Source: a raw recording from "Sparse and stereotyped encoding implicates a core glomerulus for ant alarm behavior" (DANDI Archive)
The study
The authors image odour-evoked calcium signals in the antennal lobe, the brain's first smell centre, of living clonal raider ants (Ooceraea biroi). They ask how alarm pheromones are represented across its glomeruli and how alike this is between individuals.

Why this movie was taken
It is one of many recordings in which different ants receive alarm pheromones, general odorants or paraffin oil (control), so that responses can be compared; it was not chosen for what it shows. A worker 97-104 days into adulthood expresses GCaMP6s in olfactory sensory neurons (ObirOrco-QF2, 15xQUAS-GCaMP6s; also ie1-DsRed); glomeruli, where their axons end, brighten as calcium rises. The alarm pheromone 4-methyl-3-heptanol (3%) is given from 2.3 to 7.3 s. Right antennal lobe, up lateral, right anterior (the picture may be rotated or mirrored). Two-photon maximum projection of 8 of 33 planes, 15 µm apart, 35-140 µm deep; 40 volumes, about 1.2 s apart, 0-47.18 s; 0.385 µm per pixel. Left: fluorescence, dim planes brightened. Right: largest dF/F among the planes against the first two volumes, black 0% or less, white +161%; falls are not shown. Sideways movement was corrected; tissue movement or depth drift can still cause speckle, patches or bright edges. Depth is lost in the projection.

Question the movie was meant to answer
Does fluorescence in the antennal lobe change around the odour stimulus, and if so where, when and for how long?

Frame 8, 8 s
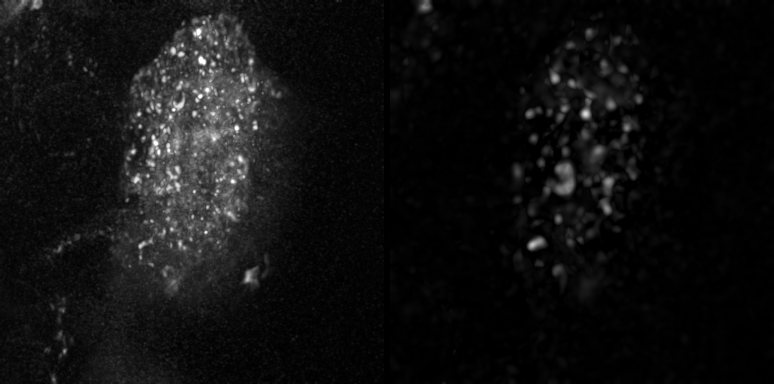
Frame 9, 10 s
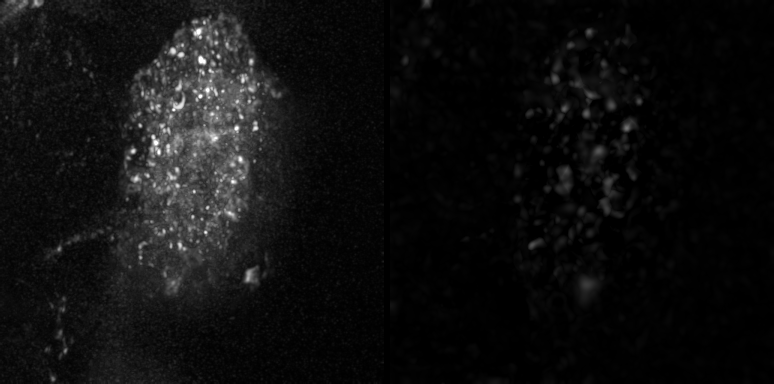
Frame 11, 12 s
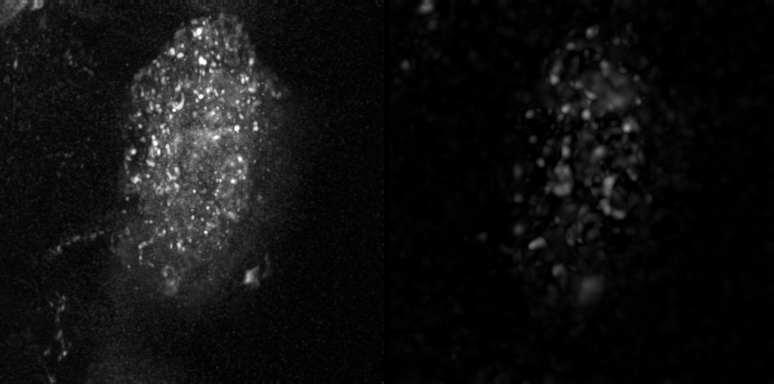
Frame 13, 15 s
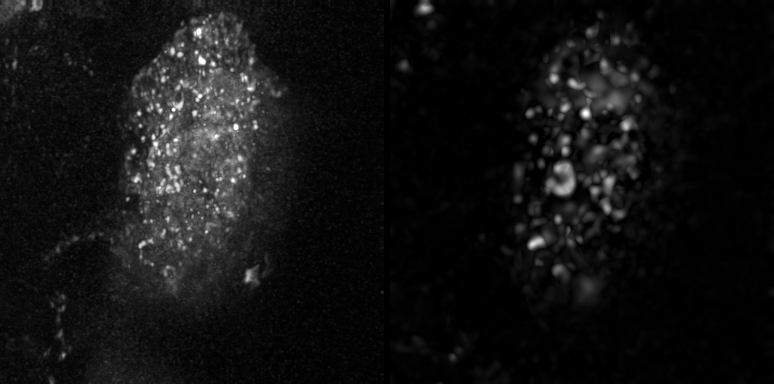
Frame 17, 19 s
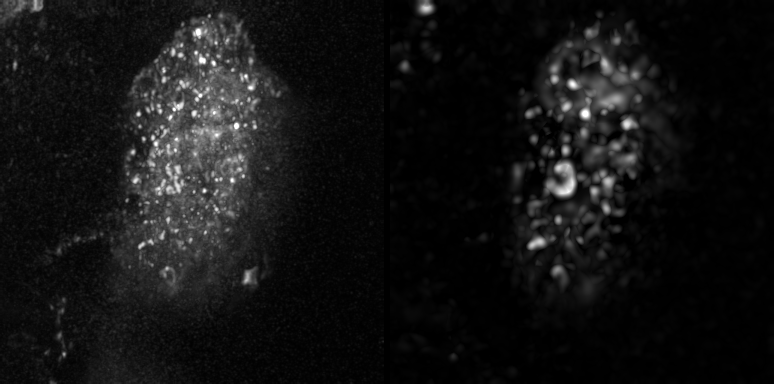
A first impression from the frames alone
A local sensory input that starts late and outlasts the 5 s pulse by about 20 s. Seen: the patch is faint at 8 s and clear at 10 s while most other signal falls. It plateaus at about 23-24% until about 16 s, then declines smoothly to near its earlier level by about 32 s, without the steps shared by spots and the lateral region. Earlier notes report the same place and time in a repeat trial in this ant, and a similar response in another ant. Known: GCaMP6s decays in seconds, so the indicator alone should not give this duration. Inference: odour may linger in sensilla or tubing, clearance may be slow, or receptor neurons may fire persistently. Persistent input to one alarm-responsive glomerulus could prolong alertness after a brief signal.

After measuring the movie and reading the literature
Real late pheromone response, cause of duration untested
One small spot in an ant's smell centre lights up about six seconds after the recorded start of a pheromone puff and stays bright for over ten seconds, but nobody measured the odour in the air, so it may simply have arrived late and cleared slowly.

Not testable here: odour vapour at the antenna, paraffin oil controls, single planes and receptor spikes. The cause of the timing is therefore inference; what follows first is what was seen.

A small medial patch in the antennal lobe, about 8 um across, rises from about 5% to 31% between 7.3 and 10.9 s, holds near 28-30% to 15.7 s, falls to half at 20.6 s and ends near 9%. The plain fluorescence rises by 25% too. None of 2,950 overlapping discs elsewhere in the lobe has such a profile. Most other change in this movie is movement, which the patch does not follow (correlation -0.20). Weak positive correlations with local image similarity in all five readable movies (0.03-0.46), and a five-component fit explaining 60%, keep a small part for drift. The maximum projection cannot make the rise from still tissue, but could admit a drifting structure; against this, the patch also appears in the steadiest ant.

It recurs in 4 of 5 other movies: a repeat in the same ant (trial correlation 0.95), hexanol in the same ant, another ant at 12%, and weakly a third. The fifth is unreadable. That makes 3 of 4 ants; matching the glomerulus between ants is inference.

Is the timing special? In the one hexanol movie, 11 of 11 other transient peaks also start at 6.0-9.7 s and fall to half at 14.5-25.4 s. These are local maxima rather than verified glomeruli, and the strongest is saturated. Companion methods give a 3 s valve delay and a peak window of frames 9-14, matching this patch. Late arrival is thus the likeliest reason for the late start.

The tail is less settled. The shared timing was not shown with heptanol, where no second clean glomerulus was found. The patch stayed above half for 12.1-16.9 s in four heptanol movies against 8.5 s in the single, stronger hexanol movie. Heptanol may cling longer to vial, tubing and antenna, or the neurons may fire or hold calcium longer; nothing here separates these.

The source paper could not be opened. The nearest paper read, PMC11265976, plots comparable time series by caption. Prolonged responses are known in carpenter ant projection neurons and fly receptor axons. This is a real response with a familiar kind of time course; only its duration with this odorant may be unreported.

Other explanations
(1) Sustained receptor firing or slow calcium clearance as the main cause of the tail: about 30%. For: longer than GCaMP6s decay (established knowledge); longer with 3-12% heptanol than with 48% hexanol. Against: long tails also at other sites in the hexanol movie; heptanol may simply cling longer to surfaces, untested. (2) Depth drift: about 5%. For: patch correlates weakly positively with local image similarity in 5 of 5 movies (0.03-0.46); five motion-laden components explain 60% of variance; planes are 15 um apart against an 8 um patch. Against: correlation with the rest of the lobe -0.20, -0.41 and 0.03 in three movies; clearest when tissue is nearest its start position; present in the steadiest ant, local similarity 0.96-0.99. (3) Response to air-flow change: about 5%; no oil movie to test it; the laboratory says each ant was checked for constant signal to oil. (4) True off-response: about 5%; onset near nominal offset, though several hexanol sites start before or at it, 6.0-7.3 s. (5) Display artefact or spliced frames: rejected by the left panel and smooth traces.

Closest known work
PMC11265976 (opened): nearest. Same species, line, laboratory and heptanol; late peak window and time series; slower decline of the 3-hexanone response in PGb of old ants. What is left as new: only the measured duration at 3-12% heptanol in one medial patch and its being longer than with 48% hexanol in one ant, unless the source paper already plots it. PMC2841603 (opened, passages): carpenter ant projection neurons, 1 s odour, slow return over several seconds and some late peaks; different cell type and odours. PMC5960692 (opened, passages): fly receptor axons with odorant-specific prolonged responses under vapour pulses checked by photoionisation detector; different species and odours. PMC5696509 (not opened, abstract opening only): dynamics depend on the neuron and odorant pair.

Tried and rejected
Rejected: that the right panel alone creates the patch (left panel rises); that it follows lobe-wide motion; that chance discs match it (0 of 2,950). My own first wording, that timing is shared by all responding glomeruli, is withdrawn: it holds for one hexanol movie only. Projection: the right panel takes the largest dF/F over 8 planes, which biases values upward and hides falls and depth; it cannot by itself make a smooth late rise from steady tissue, but it could admit a structure drifting into one sampled plane. Single-plane traces were not available. The short two-volume baseline makes absolute percentages uncertain. Flickering late peaks in rec_15996753, rec_15995037 and parts of the other movies were not counted as responses. One script stopped on an error after the hexanol list and its remaining tests were rerun.

